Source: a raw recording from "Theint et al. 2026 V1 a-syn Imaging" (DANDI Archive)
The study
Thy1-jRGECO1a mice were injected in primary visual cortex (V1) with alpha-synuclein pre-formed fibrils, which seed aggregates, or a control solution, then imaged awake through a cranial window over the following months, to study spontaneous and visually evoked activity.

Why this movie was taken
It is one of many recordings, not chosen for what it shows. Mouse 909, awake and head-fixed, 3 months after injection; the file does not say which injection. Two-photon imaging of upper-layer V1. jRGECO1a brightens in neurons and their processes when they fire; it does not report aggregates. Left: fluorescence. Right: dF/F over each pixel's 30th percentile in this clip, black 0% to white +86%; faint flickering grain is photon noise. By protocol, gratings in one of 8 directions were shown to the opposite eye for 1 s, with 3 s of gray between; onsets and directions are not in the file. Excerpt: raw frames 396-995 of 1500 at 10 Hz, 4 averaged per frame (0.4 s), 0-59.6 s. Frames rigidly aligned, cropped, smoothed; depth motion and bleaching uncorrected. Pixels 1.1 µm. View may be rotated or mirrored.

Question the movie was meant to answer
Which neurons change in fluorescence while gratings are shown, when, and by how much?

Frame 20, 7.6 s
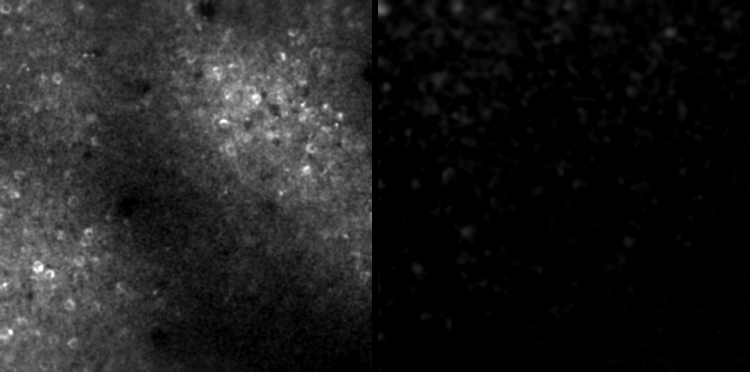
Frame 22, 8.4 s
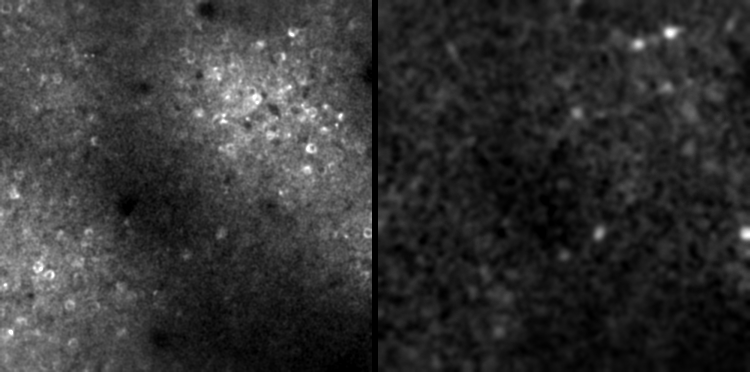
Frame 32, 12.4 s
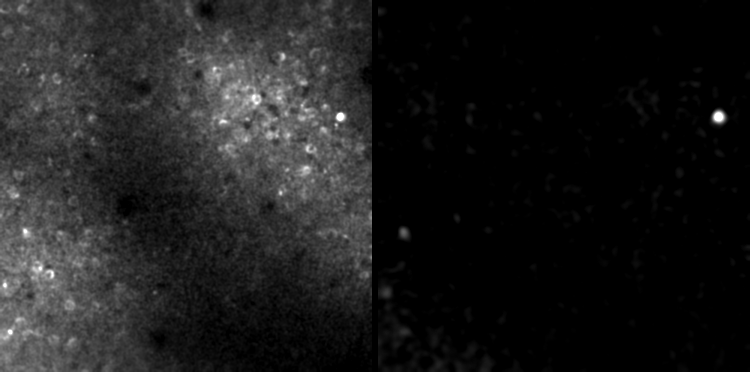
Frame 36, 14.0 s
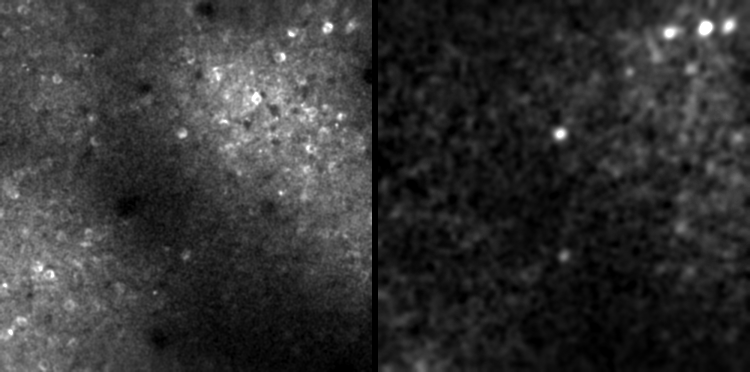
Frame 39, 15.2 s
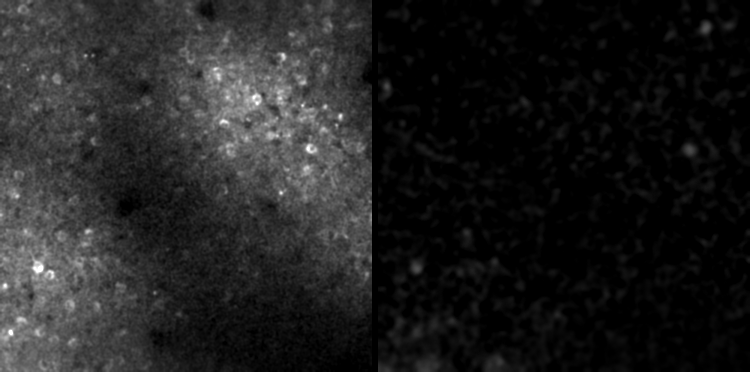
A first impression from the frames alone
The edge neuron is repeatedly low when the neuropil is high, at one phase of the 4 s cycle. Seen: in the dF/F close-ups the edge neuron's footprint becomes a dark hole in the raised neuropil at 22.0, 30.4, 38.0, 49.2-50.0 and 57.6-58.0 s. Except for 49.2 s, these times lie within about 0.4 s of the same point in the 4 s cycle. Its opening bout also dips at 1.6 s, as the neuropil rises. Its bouts or weaker rises at 11.6-12.4, 19.2-20.4, 23.6, 32.0, 34.0, 39.6-41.2, 44.0 and 47.6 s fall mostly in the lulls, though 34.0 s does not. Surrounding neuropil light should lift the footprint, so a hole suggests that tonic firing is being withdrawn and not merely that the cell fails to join. Known: mouse V1 contains neurons suppressed by visual contrast. Inference: this could be such a cell, an OFF or gray-driven cell, or a cell silenced by the shared surge. A baseline raised by tonic activity would make the hole easier to see but would not explain its timing.

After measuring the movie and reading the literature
One neuron brightens while its surroundings dim
In one minute of recording, one of 112 active cells in a mouse's visual cortex was usually dimmer when the surrounding tissue glowed and brighter when it faded, in a 4-second rhythm that matches the timing of the visual display, although the display's actual onsets were not recorded.

The test that matters most cannot be run: grating onsets, directions, running and the rest of the recording are not available. What follows concerns one cell, one movie and 15 cycles.

The first reader saw dark holes over a bright neuron when the surrounding tissue glowed. The holes are real. Raw fluorescence is then usually near its lowest (1st-27th percentile; 46th at 49.2 s) and the neuropil high (67th-98th). The 1.6 s dip is only a notch in a clipped bout.

Processing could have made the hole, but probably not its timing. A 30th-percentile baseline puts this cell at or below zero in about 30% of frames, and holes show only under raised neuropil. The 4-frame averaging, rigid alignment and display clipping blunt its steps and bout heights; they have no 4 s period. A one-minute excerpt could by luck contain aligned bouts.

The whole field fluctuates at 0.25 Hz, the protocol's rate, not dominant in the spontaneous movie. This cell runs in opposite phase, with or without neuropil correction. It is low while the neuropil is high in 10 of 15 cycles. Its fall at 0.0-0.4 s occurs in 12 of 15, and folding at nine other periods gives nothing. It is the most field-opposed of 112 footprints. Four neighbours do not dip with it.

Against this: the fall occurs in only one of the first four cycles; correction for 112 cells raises p to about 0.07; its correlation with the field alone is not significant; and a spontaneous-movie cell is more anticorrelated, though unlocked. No footprint of 119 there passes the step test at p<0.001, against six of 112 here.

Biologically, the cell seems to prefer the gray interval (about 70%). Whether firing is actively withdrawn is untested. It falls in five of six cycles without a large bout, but only to its own floor, and slowly. A late-OFF cell whose bouts end is at least as good: about eight other cells rise at the same moment. Silencing by the surge cannot be separated from stimulus drive.

Strictly similar cells were found in one of four other grating movies, in another mouse; this neuron could not be relocated.

The nearest paper opened, PMC7591255, describes neurons suppressed by high-contrast gratings, mainly VIP cells, with a long-reported 1-5% prevalence. What remains new is one candidate of unknown type. The source paper was unreadable here and the injection group is unknown, so nothing links this to alpha-synuclein.

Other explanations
1. Late-OFF or gray-period bout cell whose bouts simply end, without active suppression: about 45% (inside the 70%). For: the rise is as sharp as the fall and shared with about 8 cells; troughs reach only the floor. Against: the fall also appears in 5 of 6 cycles without a large bout.
2. Percentile-baseline display effect: explains why it LOOKS like a hole (about 90%), not the timing (<10%). By construction the cell is at or below baseline in about 30% of frames and shows as a hole only under raised neuropil; 26 of its 45 low frames had low neuropil and were not seen as holes. Against: raw low frames are phase-locked.
3. Chance alignment, arousal or running in 15 cycles, with post-hoc choice: about 20-25%. For: the 112-cell correction (about 0.07), failure in the first cycles, the anticorrelated cell in the spontaneous movie. Against: effect only at 4.0 s period, both halves agree, 0/119 in the control.
4. Motion or focus: about 5%. Lateral shift <=0.3 px. Four bright neighbours within about 45 px do not follow it (raw r = -0.14, +0.07, -0.06, -0.14) and three peak when it is low. Depth motion cannot be wholly excluded.
5. Neuropil over-subtraction or light leak: <5%. Uncorrected F is locked; surge size is proportional to brightness except in the darkest, floor-clipped 1%.
6. Silencing by the shared surge: cannot be separated from stimulus drive.

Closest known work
Nearest, PMC7591255 (opened at passages), VIP interneurons in mouse V1. Same: cells whose calcium signal falls below blank level during high-contrast gratings; it says suppressed-by-contrast neurons are a long-reported 1-5% of cells and that high spontaneous activity makes suppression below baseline possible. Differs: many cells with known onsets and contrasts, mostly VIP, suppression rare in the other lines; here one cell of unknown type in a Thy1 line (expected mainly excitatory, established knowledge), no onsets. Left as new: nothing general, only one further candidate.
PMC6181368 (opened at passages), Thy1-jRGECO1a mice with gratings: same indicator; its test selected cells with increases.
PMC4846379 (opened at passages), jRGECO1a sensor: half-decay 390 ms in V1.
PMC8643497 (opened at passages), cortical imaging after alpha-synuclein seeding: hyperactivity; no grating result found.
PMC6948932 (tried, not open); cited by PMC7591255 for VIP suppression.

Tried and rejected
Surge-triggered averages: blurred, because the neuropil rises more than once per cycle. Event-onset Rayleigh test: R = 0.52, p about 0.014, weak. Circular-shift test of the correlation with the field: 8.6th percentile, not significant. Registration to other mouse-909 movies: failed. Lateral shift, neighbours and light leak: do not explain it. Grating onset from other cells: ambiguous, groups rise at 0.0-0.4, 1.2-1.6 and 2.4-2.8 s. Folding at nine other periods: no effect. Searches for offset or negative responses: nothing closer; limit reached. Withdrawn from my first draft: 'two of four movies' with field-opposed cells (strictly one) and 'neighbours do not dip' without a measurement (now measured).

